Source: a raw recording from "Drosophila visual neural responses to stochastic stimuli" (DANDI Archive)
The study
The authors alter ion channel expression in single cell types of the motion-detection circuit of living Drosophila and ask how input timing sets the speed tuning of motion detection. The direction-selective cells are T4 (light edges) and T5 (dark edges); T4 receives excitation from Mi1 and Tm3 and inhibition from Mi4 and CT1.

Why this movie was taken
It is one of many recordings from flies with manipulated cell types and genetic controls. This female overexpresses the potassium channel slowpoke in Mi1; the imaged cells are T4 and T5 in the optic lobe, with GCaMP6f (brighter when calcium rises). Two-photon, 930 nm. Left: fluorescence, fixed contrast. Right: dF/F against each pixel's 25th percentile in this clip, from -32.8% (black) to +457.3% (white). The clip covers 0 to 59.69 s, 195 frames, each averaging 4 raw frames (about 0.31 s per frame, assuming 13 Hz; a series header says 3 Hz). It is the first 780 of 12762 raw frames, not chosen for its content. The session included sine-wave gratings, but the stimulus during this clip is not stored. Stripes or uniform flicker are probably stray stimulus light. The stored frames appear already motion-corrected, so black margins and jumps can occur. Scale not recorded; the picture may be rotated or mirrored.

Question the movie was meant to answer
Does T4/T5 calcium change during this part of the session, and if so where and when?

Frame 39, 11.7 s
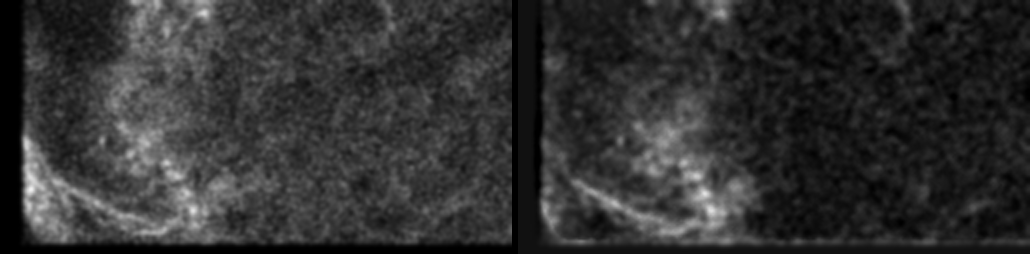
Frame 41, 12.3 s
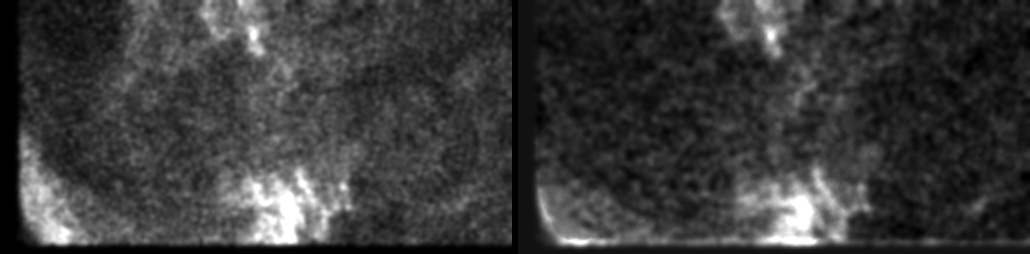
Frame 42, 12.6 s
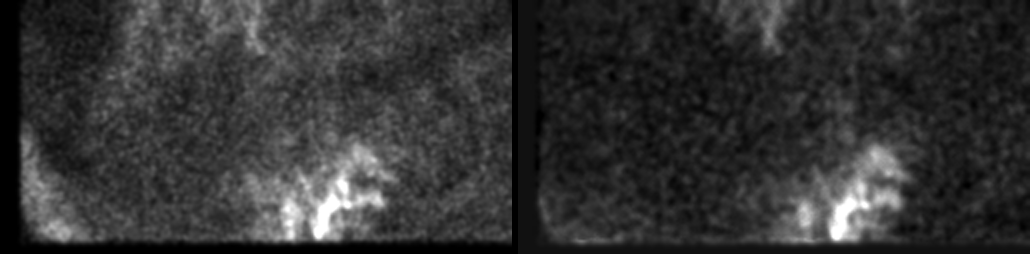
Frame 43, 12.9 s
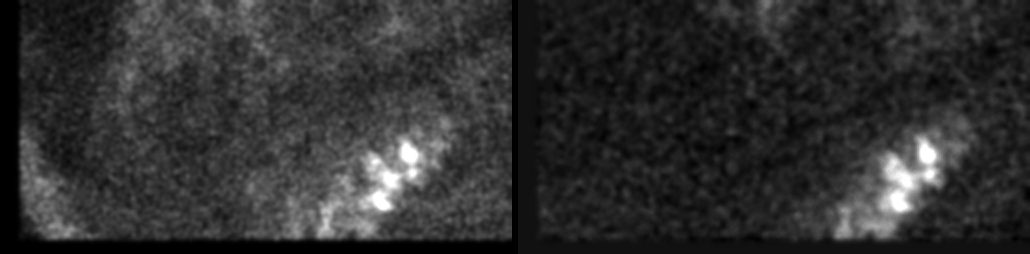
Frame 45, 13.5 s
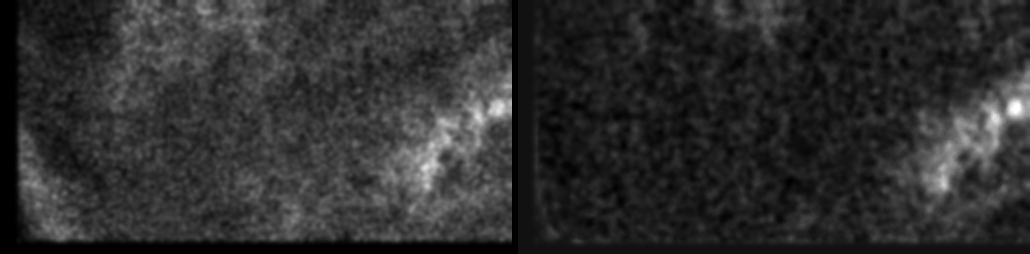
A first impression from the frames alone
The wedge joins only alternate calcium sweeps, although the terminals respond in all four. Seen: the wedge rises to about 190% above baseline in sweep 1 and 110% in sweep 3, but only about 30% in sweep 2 and not at all in sweep 4, while terminals are strongly active every time. The background climbs around sweeps 1 and 3 and falls around 2 and 4. Established: T4 dendrites lie in the medulla and respond to light edges; T5 responds to dark edges, and both project to the lobula plate. Inference: the wedge holds T4 dendrites, and light and dark edges alternate. If so, one mixed T4/T5 recording could be split by pathway using wedge activity alone, and T5 sweeps would be a within-fly reference for a manipulation that acts on T4's input Mi1.

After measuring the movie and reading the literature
A side strip answers only brightening edges
In five of five flies where it is visible, a strip of nerve-cell processes beside the main motion area lights up strongly in only two of four waves of activity, apparently those caused by bright edges, and is most likely the input branches of the light-edge cells (T4).

No stimulus log is stored and the source paper could not be opened, so the two decisive tests, matching sweeps to logged edges and imaging T4 or T5 alone, could not be run. What follows is seen unless marked as inference.

T4 and T5 are the fly's first direction-selective cells. T4 gathers input in the deepest medulla layer and answers light edges; T5 gathers input in the lobula and answers dark edges; both end in the lobula plate (established). Labelling both mixes them at the terminals but keeps them apart at the dendrites.

The reader saw a wedge beside the neuropil join sweeps 1 and 3 of four. The pixels agree: 187%, 19%, 142% and 3%, against 121%, 122%, 117% and 70% in the brightest terminals. The pattern survives moving the region and removing stray light. Four raw frames are averaged, and a brief response would be diluted, but terminals averaged in the same way respond in all four sweeps. Display clipping lowers the sweep-1 peak and cannot create silence in sweeps 2 and 4. The clip is an excerpt with one presentation of each sweep.

The strip is in view in five of six flies, and all five show the alternation, three of them controls. The ratio of active to quiet sweeps stays at or above 3.4 for every region tested.

Edge polarity is inferred. Dark tissue gains background after sweeps 1 and 3 in five of five flies and loses it after 4 in five and clearly after 2 in four. In the main movie the step is similar in dark and bright tissue, as leaking screen light would be. Direction is an unlikely cause: in the three flies where travel is readable, sweeps 1 and 2 run one way and 3 and 4 the other.

Identity is inferred too. In the two flies whose strip fills the frame, activity travels along it and reverses between sweeps 1 and 3; reversal is small in two flies and absent in the dimmest. Gap fibres follow the strip clearly in two of three movies, which fits uncrossed T4 axons. In one Mi1-slowpoke fly the terminals also answered dark sweeps weakly, so its strip silence says less.

The result is ordinary biology seen in raw data. The nearest opened paper already reports light-edge selectivity and medulla layer 10 dendrites for T4, and mixed terminals are already sorted by edge contrast. Only the practical use as an internal marker remains, and it is untested.

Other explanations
1) Strip outside the visual positions covered in sweeps 2 and 4: co-timed terminals answer those sweeps in main and 3 controls (91-100% pass 60%). In rec_15982486 only 44% do, so there this rival, or generally weak dark responses, is not excluded. About 2%.
2) Direction rather than polarity: in 3/5 flies with readable travel each direction has one wedge-on and one wedge-off sweep. About 2%.
3) Stray light, motion or display artefact: background step about 30 units against wedge rises of hundreds; subtraction, ROI shifts and motion leave the effect; clipping only shrinks the sweep-1 peak. Under 1%.
4) Polarity reversed, strip is lobula T5: stray light should add to the detector, so a rise should mean a brighter screen; not excluded without a log. About 3%.
5) Another labelled ON-responding process (driver leak): fits the timing; needs off-target label in all 5 flies. About 3%.
6) Mi1-slowpoke as the cause: rejected, 3/3 controls with a strip show it.

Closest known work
PMC7069908 (opened, passages), nearest: review citing Maisak et al. 2013; T4 from medulla layer 10 answers ON edges with little or no OFF response, T5 from the lobula the reverse. Same selectivity and anatomy; differs in treating the cell types separately. What is left as new is only that the split is visible as a side strip in this dataset's mixed recordings.
PMC13211874 (opened, passages): T4/T5 GCaMP6f recordings start with ON and OFF edges in four directions, and pixels with contrast selectivity under 0.5 are excluded to obtain clean T4 or T5 responses. Same goal; uses terminals, not the strip.
PMC5582866 (opened, passages): T4 and T5 labelled together, studied with bright or dark spots in the lobula plate; states where the dendrites lie.
PMC6797552 (opened, passages): T4 axons run uncrossed from medulla to lobula plate. Anatomy only.
PMC5047565 (not opened; abstract): imaging of T4/T5 terminals by direction.

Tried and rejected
Retinotopic mismatch: co-timed terminals; rejected in 4 flies, open in rec_15982486. Stray light: subtracted in main, effect stays. Motion and ROI placement: tested. Clipping: present at sweep-1 peaks in main 56%, rec_15982426 32%, rec_15982687 44%. Genotype cause: rejected.
Went against or did not help: no strip reversal in rec_15982636; travel direction unclear in two movies; weak background drop after sweep 2 in rec_15982687; 30% of smoothed strip pixels pass 60% in sweep 2 in rec_15982426; gap fibres in main only weakly alternate; no dark-only fibre tract at lower right except in rec_15982456; whole-neuropil terminals themselves lean to sweeps 1 and 3 in rec_15982426 and strongly in rec_15982486. One script failed on a library argument and was rerun.

